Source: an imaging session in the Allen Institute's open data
# A tuned patch of dendrite on a neuron that barely follows the screen

For 72 minutes, membrane voltage was imaged at eight places on the dendrites of one neuron in the primary visual cortex of an awake mouse. Taken as a whole, the neuron hardly seemed visual. Its branches rose and fell together in large swings, and the gratings on the screen predicted less than half a percent of that variance. A small fidget on the wheel came with a deflection more than three times the size of the average response to a grating.

Yet one imaged stretch of dendrite, about 11 µm long, carried a clear visual signal on top of the shared voltage. It preferred one orientation, lost most of its response when that orientation was repeated, and largely regained it after a pause of about a second. The other seven sites showed no sign of receiving this signal. Here the selectivity of a piece of dendrite was a poor guide to the other branches.

## The cell and the experiment

A cortical pyramidal neuron collects thousands of synapses on thin branches. Each synapse changes the voltage most where it lands, and only part of that change spreads. The voltage at any point is therefore a sum of what the whole cell is doing and what is arriving nearby. Watching several branches at once allows the two to be separated.

This neuron belonged to a six-month-old male mouse and had been imaged in earlier sessions. It expressed the voltage indicator ASAP7y, under a sparse labelling scheme aimed at excitatory cells. Its shape and depth suggest a pyramidal cell in upper layer 2/3. Four segments lay 93 µm deep and four lay 139 µm deep. They were 11 to 33 µm long and up to about 170 µm apart. The cell body was not recorded and single spikes could not be resolved, so nothing here describes the neuron's output.

Sizes are percent changes in fluorescence, with standard errors. Dimming is read as depolarisation, as for most indicators of this family. That sign is an assumption, and there is no calibration in millivolts. "Shared voltage" means the signal common to all eight segments. "Local signal" means what one segment did beyond what the other seven predict.

The mouse was head-fixed on a wheel and had no task. It first saw drifting gratings in 14 mixed directions, each shown for 367 ms with 333 ms of grey between, and occasional still or blank trials. Then a single grating repeated for 27 minutes, occasionally coming early, late or not at all. The mixed directions returned, followed by a rapid grating sequence, the single grating at irregular intervals, replayed visual motion, a noise film and small patches for mapping the receptive field. Visual latencies are counted from the measured change of light on the screen.

## The branches share one restless voltage

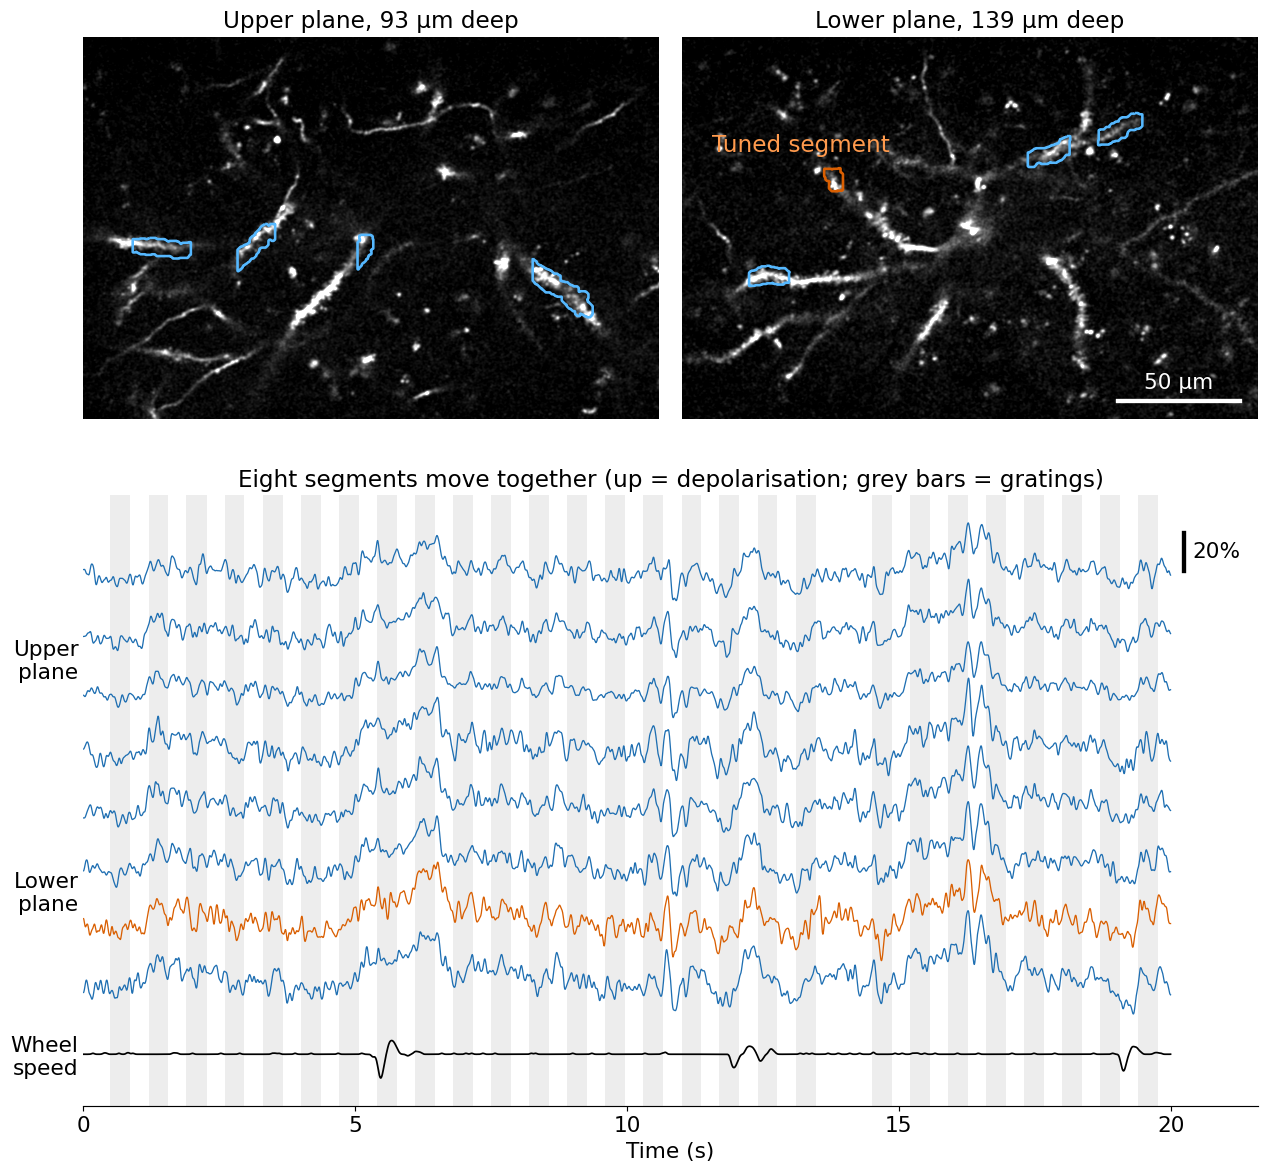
The traces show an unusually lively 20 seconds, but the agreement between branches held across the session. Between 0.1 and 8 Hz, and allowing for photon noise, pairs of segments had a median correlation of 0.91 (range 0.82 to 0.98). Distant pairs agreed as well as close ones.

These figures leave out a flicker that made some branches look independent. It was probably optical, because its strength followed position along one axis of the microscope's field almost perfectly (r = 0.997), whatever the branch or depth. With the flicker left in, the median correlation is 0.81.

The shared voltage had a standard deviation of about 4.5% and lost most of its memory in 0.4 s. It also made 117 large depolarising excursions, about one every 37 s, against only 39 equally extreme hyperpolarising ones. The typical depolarisation reached 14%, lasted 0.3 s at half height and involved all eight segments. These events were not locked to the gratings.

The swings continued on a blank screen. In the longer grey pauses of the irregular block, which lasted a few seconds at most, fluctuations measured 4.2%, compared with 4.5% during gratings, and they were spread over the branches in the same proportions. In the first 40 minutes, the timing of the gratings predicted at most 0.2% of the shared variance in held-out data. Wheel movement predicted about 2%. Nearly all the rest is unexplained, although the pupil and face were not available to test.

The likely source is ongoing cortical activity that reaches many branches at once, smoothed further by current flowing between them. These data cannot separate common input from electrical coupling.

## One segment has an orientation of its own

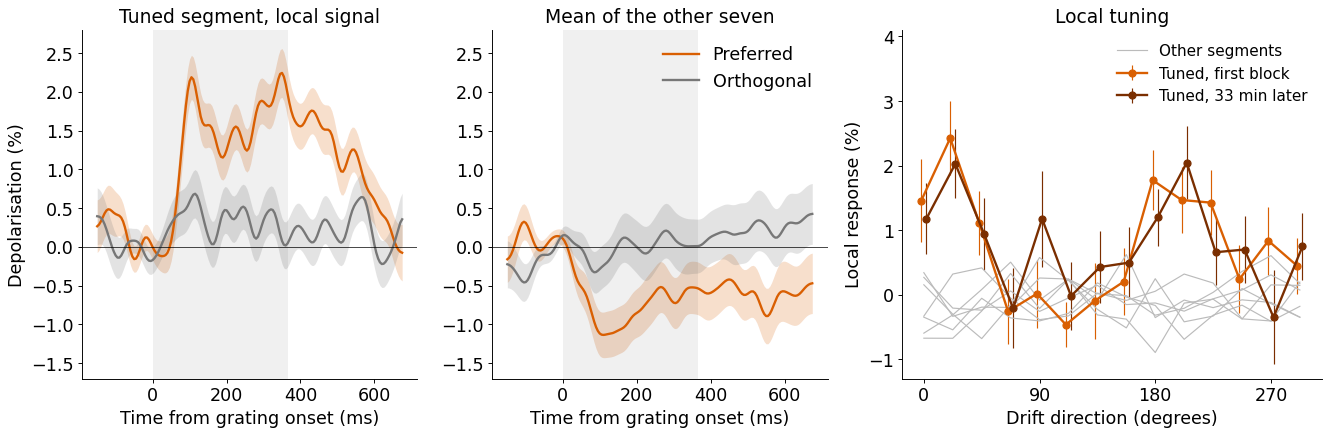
The exception lay in the lower plane, about 60 µm from the point where the dendrites converge. Gratings drifting at 0° or 22.5°, or in the two opposite directions, raised its local signal by 1.7 ± 0.2%. Orthogonal gratings raised it by 0.3 ± 0.2%. The response reached half height at about 80 ms, peaked first at 105 ms and outlasted the grating. Opposite directions worked about equally well, so the segment was selective for the tilt of the stripes.

The preference was stable. It was 19° in the first mixed block, 13° in the second, and 16° in the rapid sequence, where the tuning was shallower. None of 10,000 shuffles of the grating labels produced tuning this strong in any segment. The next best segment leaned towards the orthogonal orientation, with about a quarter of the strength. The tuned response was just as large, 1.8 ± 0.2%, when the wheel was still. Its delay and its persistence after the grating argue against stray light from the screen.

The other branches did not follow. During the preferred gratings, the other seven segments hyperpolarised by 0.75 ± 0.27%. The tuned segment's net depolarisation was therefore only 0.8 ± 0.4%. With the shared swings left in, its tuning was faint, detectable in the first mixed block and the rapid sequence but not in the second mixed block. Its selectivity shows best as a voltage difference between one branch and the others. No other site appeared to lie on that branch, so the signal could extend well beyond the 11 µm imaged.

A second, smaller local signal had the opposite sign. One upper segment fell 0.37 ± 0.05% below the rest of the tree 100 to 200 ms after the repeated grating appeared. It did so again in the irregular block, by 0.61 ± 0.15%. Local inhibition or a local withdrawal of excitation could each do this.

Other work makes such local signals plausible. Calcium imaging has found orientation-tuned input sites on layer 2/3 dendrites whose preferences differ from that of the cell (Jia and colleagues, 2010). Voltage imaging in somatosensory cortex found that isolated synaptic potentials are strongly attenuated before they reach the cell body (Cornejo and colleagues, 2026). The probable mechanism here is one strong synapse, or several similarly tuned ones, on this branch.

One rival remains open. A labelled fibre from another neuron could pass through the same spot and add its own tuned signal, and this segment was the smallest and among the dimmest. It follows the shared voltage closely and the image shows no obvious crossing fibre, but a faint one would be missed.

## Repetition wears the local response down, and a pause restores it

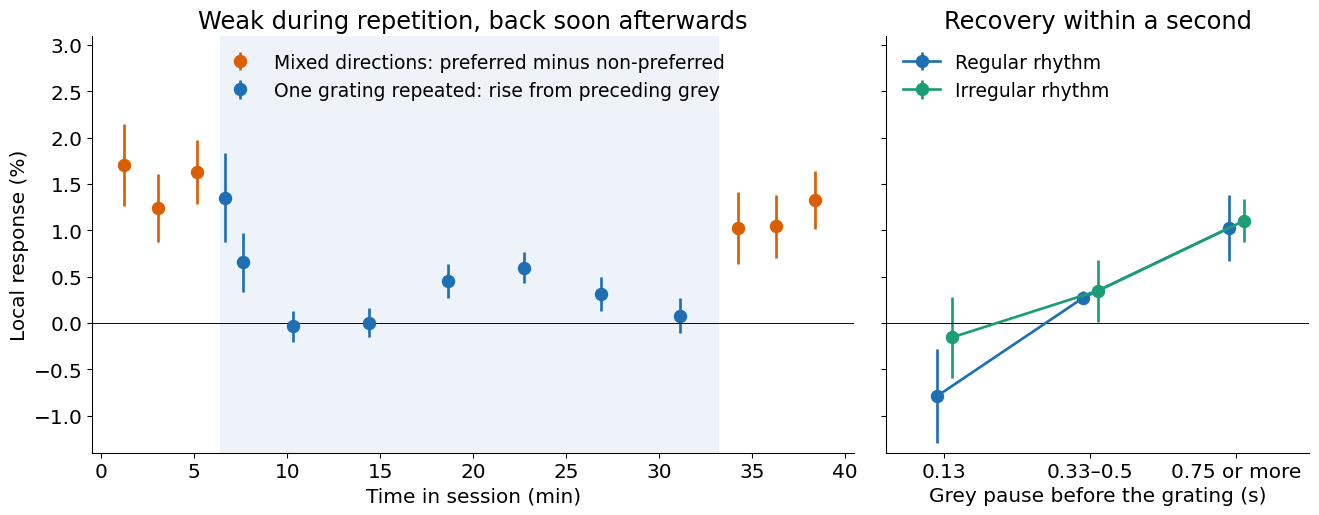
The grating repeated for 27 minutes happened to be one that this segment liked. Among mixed directions it evoked 1.3 ± 0.4%. After the first two minutes of repetition it averaged only 0.23 ± 0.07%, so about four-fifths of the response had gone. The loss may have built up gradually, with 1.4 ± 0.5% over the first 50 repeats and 0.7 ± 0.3% over the next hundred, but so few trials fix its speed poorly. Running is not the cause, because the response was equally small when the mouse was still.

A short rest undid most of the loss. During the repetitions, a grating that followed a pause of about a second evoked 1.0 ± 0.4%, against 0.27 ± 0.07% after pauses of a third to half a second. After the shortest pause, 0.13 s, no response was measurable, although the tail of the previous response blurs that estimate.

Nor did 27 minutes of repetition leave a clear lasting mark. In the first two minutes after mixed directions returned, preferred gratings already exceeded non-preferred ones by 1.0 ± 0.4%. Over the next four minutes the margin was 1.2 ± 0.2%, against 1.5 ± 0.2% before the repetitions, and there was no reliable upward trend. This return rules out fading of the indicator as the main cause of the loss.

Even one recent presentation may weaken the input. In the first mixed block, the margin was 0.8 ± 0.3% when either of the two preceding gratings had also been a preferred one, and 2.0 ± 0.3% otherwise. The second mixed block showed no such difference (1.2% and 1.1%), so this effect is uncertain.

A guess that fits is an input that tires with use and needs about a second to recover. Among mixed directions, preferred gratings came nearly three seconds apart on average, which would usually leave it enough time. Depletion of synaptic vesicles would behave this way. So would adaptation in the presynaptic neurons, and the dendrite's voltage cannot distinguish the two.

## Broken timing produces no clear error signal

The protocol asks whether cortex signals violations of an expected rhythm. For the tuned segment, the larger response to a late grating might look like surprise. But the same dependence on the pause appeared in the irregular block, where there was no rhythm to violate: 1.1 ± 0.2% after long pauses and 0.3 ± 0.3% after pauses of a third to half a second. Elapsed time is enough to explain it.

The segment also seemed to respond to the 35 omitted gratings, by 1.4 ± 0.5%. However, the 35 very late gratings left the screen equally blank at the expected moment, and there the signal went the other way, by 1.0 ± 0.5%. Across all 70 missed beats the change was 0.2 ± 0.4%, so the apparent omission response was probably chance.

The shared voltage did not reliably distinguish omitted, early or late gratings from ordinary ones. The largest difference, an extra hyperpolarisation of 1.0 ± 0.6% after very late gratings, was within the reach of chance. With 35 trials of each kind, effects below about 2% could have been missed. That limit is larger than the tree's ordinary visual response, so only a large error signal is excluded.

## The whole tree dips just before a fidget

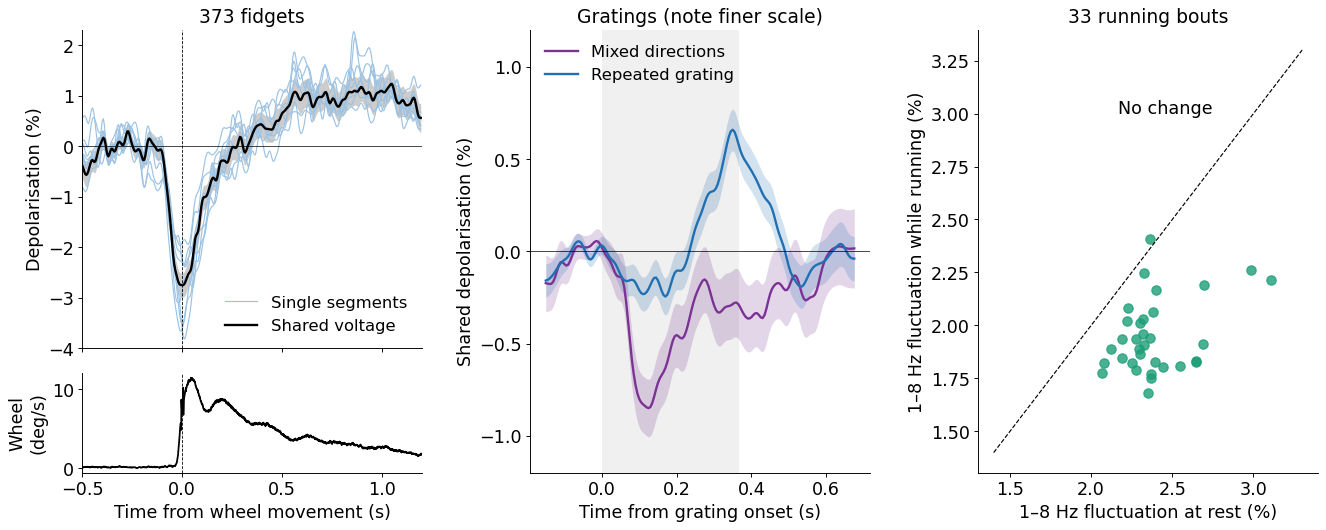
The mouse mostly sat still, but about every eight seconds it shifted on the wheel. There were 373 such fidgets away from running bouts. The typical one turned the wheel by less than two degrees, usually backwards.

At these moments the shared voltage fell by 2.6 ± 0.2%, far beyond anything found at randomly shifted times. All eight segments took part, and the voltage fell in 76% of single fidgets, where chance would give half. The dip began about 85 ms before the wheel registered the movement and reached half depth 65 ms before, ahead of even the first creep of the wheel. It was about 160 ms wide at half depth. A depolarisation of 1.1 ± 0.2% followed, from roughly half a second onwards.

The dip depended only weakly on the size of the movement. It was 1.9% for the smallest third of fidgets and 2.8% for the largest third, which were more than four times bigger. It was much the same during gratings (2.8%) and grey screen (3.0%), which argues against an effect of the image slipping across the retina.

Movement of the brain is the obvious rival, since muscles can tense before the wheel turns. Several observations favour real voltage. All eight segments brightened, in both planes, whereas displacement would be expected to dim at least some. The dip was distributed over the segments in nearly the same proportions as the ongoing fluctuations (r = 0.90). Trial-to-trial spread also shrank by about 8% just afterwards, where an added artefact should enlarge it. Still, with no voltage-insensitive reference signal, a mechanical contribution cannot be excluded.

A signal tied to the motor command is the probable cause. In mouse auditory cortex, motor input recruits local inhibition before movements begin (Schneider and colleagues, 2014). Visual cortex receives a non-visual input from the pulvinar around eye movements (Miura and Scanziani, 2022), and the eyes may have moved during these fidgets. One test did not support direct inhibition: the dip was not reliably larger when the cell started out more depolarised, as a greater driving force would predict. A brief pause in background excitation fits equally well.

## Gratings give the whole tree only a nudge

Averaged over mixed directions, a grating's first effect on the shared voltage was a hyperpolarisation of 0.74 ± 0.14%. It reached half depth at about 75 ms and was deepest near 125 ms, and it appeared in both mixed blocks. This resembles the known dominance of inhibition in visual responses of awake cortex (Haider and colleagues, 2013). Full-screen gratings probably recruit broadly tuned interneurons while supplying this cell with little excitation.

The repeated grating produced a smaller dip, 0.19 ± 0.08%, followed by a late hump that peaked at 350 ms and stood 0.61 ± 0.07% above the voltage on either side. Unlike the tuned local response, the hump showed no sign of wearing out. It measured 0.61% in the first quarter of the repetitions and 0.65% in the last, and was no larger when the same grating appeared among mixed directions (0.3 ± 0.4%). It persisted under irregular timing, at 0.40 ± 0.15%, so it does not need a predictable rhythm. The grating always began at the same phase, and the hump may simply mark a stripe reaching the cell's inputs.

The shared voltage favoured about 120° in the second mixed block, but no preference held up across blocks, and the small patches revealed no coherent receptive field. Its fast fluctuations during two showings of the five-minute film correlated at only 0.05, though this was above chance. The screen may have been poorly placed for this cell, or the stimuli poorly suited to it, so its weak responses should not be taken as typical of the layer.

## Running quiets the fluctuations

The mouse ran for 9% of the session, mostly in the last half hour, in bouts of typically eight seconds. In 32 of 33 bouts, the shared fluctuations between 1 and 8 Hz were smaller than during nearby rest, by 18% on average. The flicker did not change, and shaking would be expected to add variance, so this quieting is probably real.

During running the shared signal also lay 2.0 ± 0.4% on the depolarised side of nearby rest, though only 0.5 ± 0.5% above the seconds just before the bout. It then lay 1.1 ± 0.3% below its baseline 5 to 20 s after the mouse stopped. These slow changes are less secure. The shift during running ranged from 0.8% to 3.5% across segments and tracked their position in the field, which suggests some displacement of tissue. Changes in blood flow could also contribute.

Electrode recordings show that running depolarises and steadies neurons in visual cortex, with noradrenaline supporting the depolarisation (Polack and colleagues, 2013). Population voltage imaging shows depolarisation followed by hyperpolarisation (Shimaoka and colleagues, 2018). A similar change of cortical state probably occurred here. There were too few running trials to tell whether it altered the tuned response.

## What this one cell suggests

This is one neuron in one mouse, and its indicator lost half to three-quarters of its brightness over the session. The shared fluctuations shrank by about a quarter and the fidget dip by nearly half. Those gradual declines cannot be read as biology.

Within these limits, the dendrites carried two kinds of signal. Ongoing activity, fidgets and running acted on the whole tree. The one sharply selective visual signal appeared on a single branch, and its strength depended on how recently the same stripes had been shown. It may be that such an input influences firing only when it coincides with others, or with one of the large shared depolarisations. Testing that would require recording the cell body and this branch together.

